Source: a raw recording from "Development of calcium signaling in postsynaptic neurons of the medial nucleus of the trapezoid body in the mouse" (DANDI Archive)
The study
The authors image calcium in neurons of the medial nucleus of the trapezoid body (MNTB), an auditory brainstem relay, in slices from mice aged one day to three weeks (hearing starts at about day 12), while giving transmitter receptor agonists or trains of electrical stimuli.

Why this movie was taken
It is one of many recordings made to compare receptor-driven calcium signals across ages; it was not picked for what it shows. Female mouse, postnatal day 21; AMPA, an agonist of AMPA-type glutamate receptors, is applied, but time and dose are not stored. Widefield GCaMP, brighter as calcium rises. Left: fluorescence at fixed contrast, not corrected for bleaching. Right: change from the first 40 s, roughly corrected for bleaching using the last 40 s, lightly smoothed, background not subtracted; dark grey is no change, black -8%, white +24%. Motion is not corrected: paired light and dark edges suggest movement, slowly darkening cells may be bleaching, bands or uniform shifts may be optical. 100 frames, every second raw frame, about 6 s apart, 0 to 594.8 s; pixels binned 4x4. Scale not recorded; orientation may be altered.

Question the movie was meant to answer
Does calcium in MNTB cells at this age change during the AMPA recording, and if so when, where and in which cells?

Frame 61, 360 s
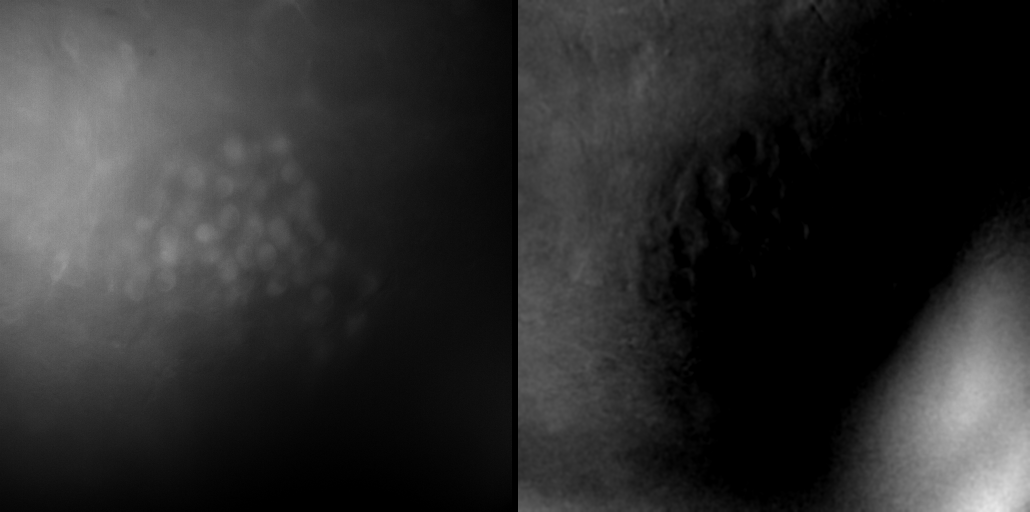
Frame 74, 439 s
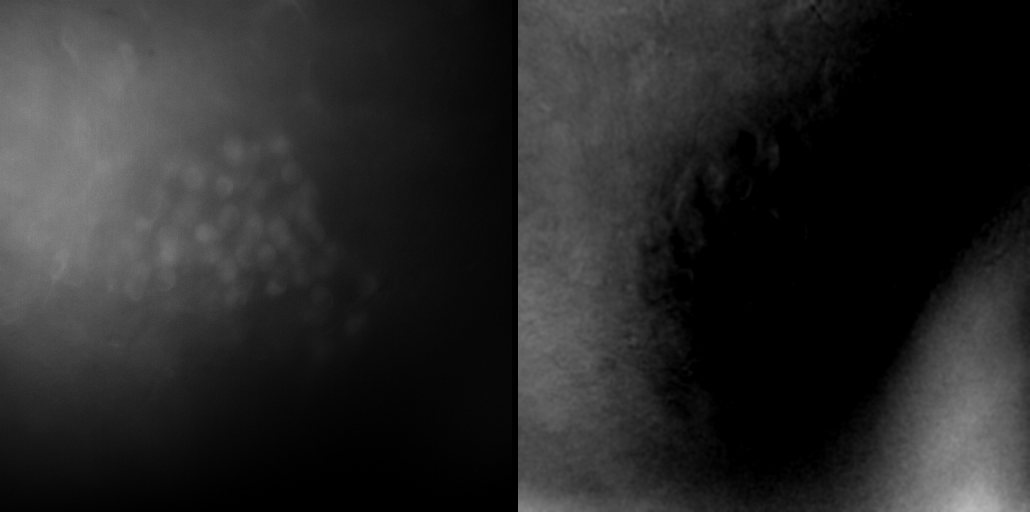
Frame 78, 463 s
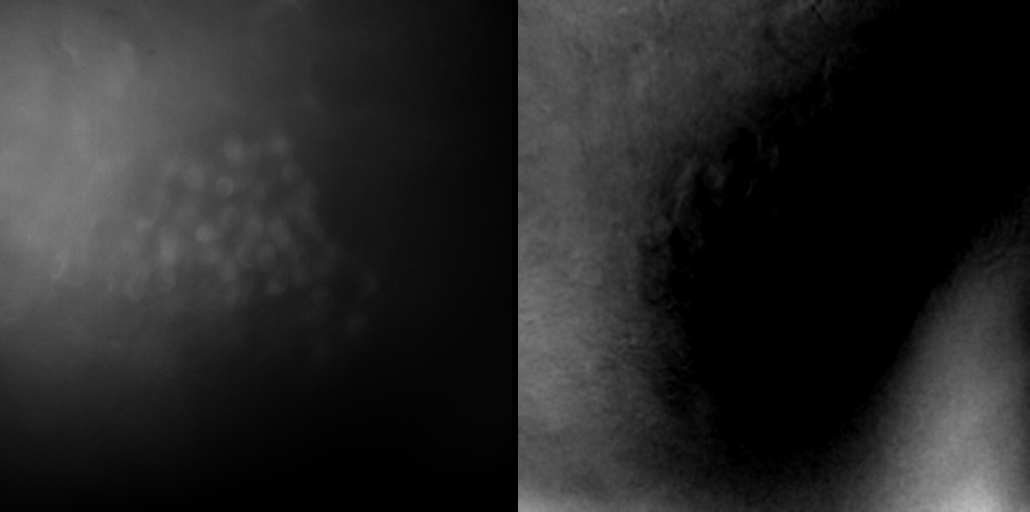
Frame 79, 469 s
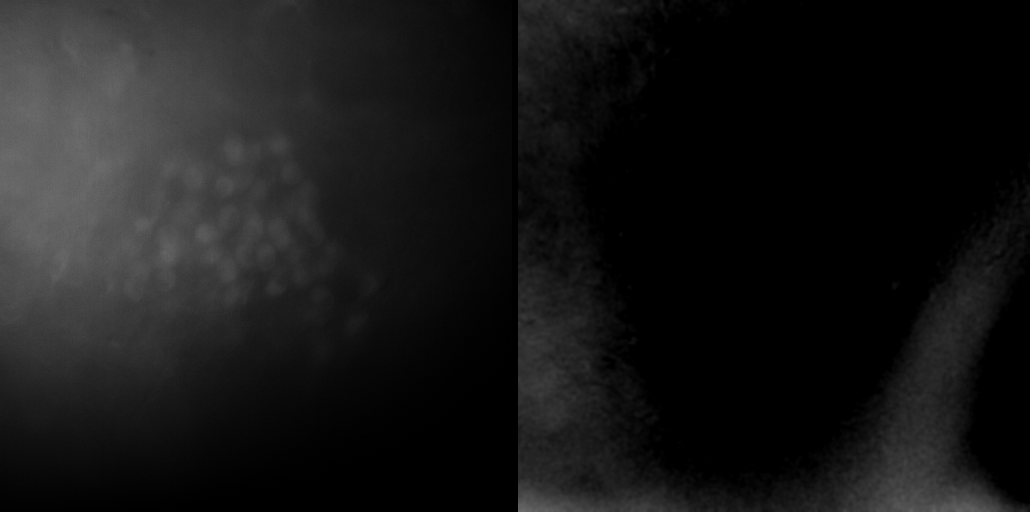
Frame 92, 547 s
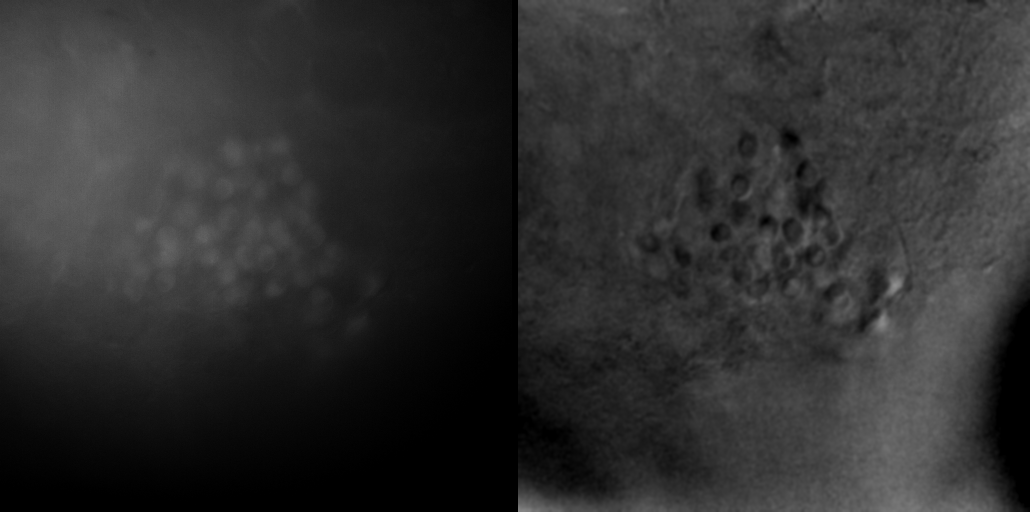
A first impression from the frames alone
Principal neurons are recruited one by one over minutes, with most staying silent. Seen in raw fluorescence relative to neighbours: two somata rise from about 366 s, at least four from about 427 s and at least three at 487-511 s, each by 2-4% over roughly 20-40 s and most declining slowly. Only about ten of some 45 resolved somata do this. Inference: with a common bath agonist, staggered single-cell onsets suggest cell-specific thresholds set by potassium conductance, buffering, receptors or health. Slow drug penetration with depth is an alternative.

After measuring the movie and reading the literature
Auditory neurons brighten at different times during AMPA
In one brain-slice recording labelled AMPA from a three-week-old mouse, 7 of 39 auditory relay neurons clearly showed brief calcium rises between about 6 and 8 minutes, and 7 more did less securely later, while most neighbours showed no detectable rise; the cause was not tested.

What could not be tested comes first. The dataset offered no drug-free or blocker movie, AMPA timing is not stored, and depth was not measured. What follows shows that cells brighten at different times, not why.

MNTB principal neurons are compact round cells in an auditory relay. In this P21 GCaMP6f slice, after correcting for shift and focus, 2 of 39 somata brighten between frames 57-61 and 65-69, and 5 more between 65-69 and 74-77, against 0 of 24 non-soma spots each time. Half-rise times are 378-380 s and 427-437 s, and most decay by half within about a minute. The rises are small against the haze, 1-4%, but roughly a quarter to a half of each soma's own excess light. Patches are soma-shaped. No soma passes in two early control windows or across the 10% dimming step at frame 40.

Seven further somata rise in the last group, but the image shifts and the lamp dips then, and 5 somata fall (two are earlier responders decaying). These are less secure. The total is therefore 7 secure and 14 possible of 39. A slow rise near 303 s shows the process begins before frame 62. The rest are undetected rather than proven silent. Onsets look grouped, yet no more than chance would give (p 0.12).

The pattern recurs in a P14 AMPA movie, 31 of 57 soma-like spots, mostly at 150-300 s, and less cleanly in another P21 AMPA movie with strong drift. The same mouse's NMDA/DHPG movie shows 1 of 18, but it has fewer cells and fades less (0.78 against 0.60), so it is a weak control.

Patches mainly outside the cluster brighten at about 150-198 s, perhaps marking drug arrival. In the second P21 movie 5 of 11 early patches lie in or at the cluster, so I do not claim a general outside-first order.

Could the processing have made this? The analysis used the unprojected left panel, not the baseline-corrected right panel. Binning, 8-bit scaling and taking every second frame cannot create rises confined to some somata, but widefield haze dilutes them and could hide others or mix depths. Motion terms explain much of the change in several cells.

AMPA-driven rises delayed by drug access, cell threshold or both is the best guess. Injury or light-damage activity and washout remain possible. Thresholds as the main cause is about 0.35.

The source paper averages 8-12 chosen cells and reports a falling AMPA response, 9.1% at P21; I found no discussion of timing. The nearest opened paper, PMC12839610, already shows non-simultaneous agonist responses in hippocampus, with tests of inhibition. Only the setting and minute-scale lags are new. The practical caution is that averaging cells with different onsets can lower and broaden a mean response.

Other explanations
1. Slow drug penetration or depth, about 0.35. For: bath application. Against, weakly: cells outside the cluster brighten about 200 s earlier, and onset does not track edge sharpness (rho 0.32, p 0.25, n=15; P14 rho 0.13, p 0.44). Sharpness is a poor depth measure and n is small. For it: onset trends with y (rho 0.53, p 0.04, uncorrected, includes cells outside the cluster). Not excluded.

2. Motion, focus or lamp, about 0.05 for the secure 7, 0.4 for the last 7. For: a 6% lamp step just before group 1, a 0.6 px lateral jump at group 2, a lamp dip and shift at the last group. In single-cell fits, motion/focus terms explained as much or more variance than a disc in cells 27, 28, 29, 34 and 25, and about equal in 39. Against: a disc remains after those terms, neighbours do not change, and the step at frame 40 gives 0 of 39.

3. Spontaneous, light-damage or injury transients, about 0.25. For: late timing, no drug-free control, and this movie fades more (to 0.60) than the same mouse's NMDA/DHPG movie (to 0.78), so that movie is not a matched control. Against: at P14 they come mostly at 150-300 s and stop.

4. Washout or rebound, about 0.15. For: if AMPA lasted 3 min, as stated for DHPG, most rises fall at or after its end. Duration for AMPA was not found.

5. Inhibition from early-responding glycinergic cells delaying the rest, about 0.1. No blocker tested.

6. Shared physical trigger, about 0.05-0.1. Grouping is not beyond chance (p 0.12).

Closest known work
Nearest opened: PMC12839610 (passages read). Hippocampal cultures and adult slices respond non-simultaneously to glutamate agonists and depolarisation; GABAergic cells lead by about 20-80 s, and in culture GABA-A block removes the lag. Same: per-cell, delayed responses to a bath agonist. Different: hippocampus, domoic acid, identified cell types, blocker tests. Left as new here: only the setting (MNTB, AMPA) and lags of minutes, with no mechanism.

PMC13679670 (opened; source): same nucleus, agonist and ages; averaged amplitude and area, no per-cell timing found.

PMC8705177 (abstract only): cultured GABAergic subsets respond fast to domoic acid and ATPA.

PMC11232372 (abstract only): slice-injury calcium changes, relevant to the injury rival.

Seven searches surfaced no report of staggered agonist responses in MNTB.

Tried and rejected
Against my reading or withdrawn:
- Grouped onsets as evidence of a shared cause: p 0.12, withdrawn.
- "Same mouse NMDA/DHPG movie fades similarly": wrong, 0.78 against 0.60, withdrawn.
- "Outside cells first" as a repeated finding: 5 of 11 early patches in the second P21 movie are in or at the cluster, narrowed to one movie.
- Cells 17 and 9 as responders: fail the corrected test. Cell 15 at 184 s fails too.
- Last group: falls nearly match rises (7 up, 5 down; uncorrected 7 against 9).
- A null window had 2 of 39 somata and 1 of 24 non-soma above threshold.
- Loose detection in the main movie: 16 rising and 6 falling of 91 spots.
- Second P21 movie: 59 rising and 34 falling with loose detection.

Other:
- Forward gamma fitted worse.
- Onset against x, y, sharpness, brightness, contrast: isolated p values (main y 0.04; P21 contrast 0.002; P14 brightness 0.002) do not repeat and are uncorrected.
- Peaks in the dim lower right and at the frame edge are optical drift.

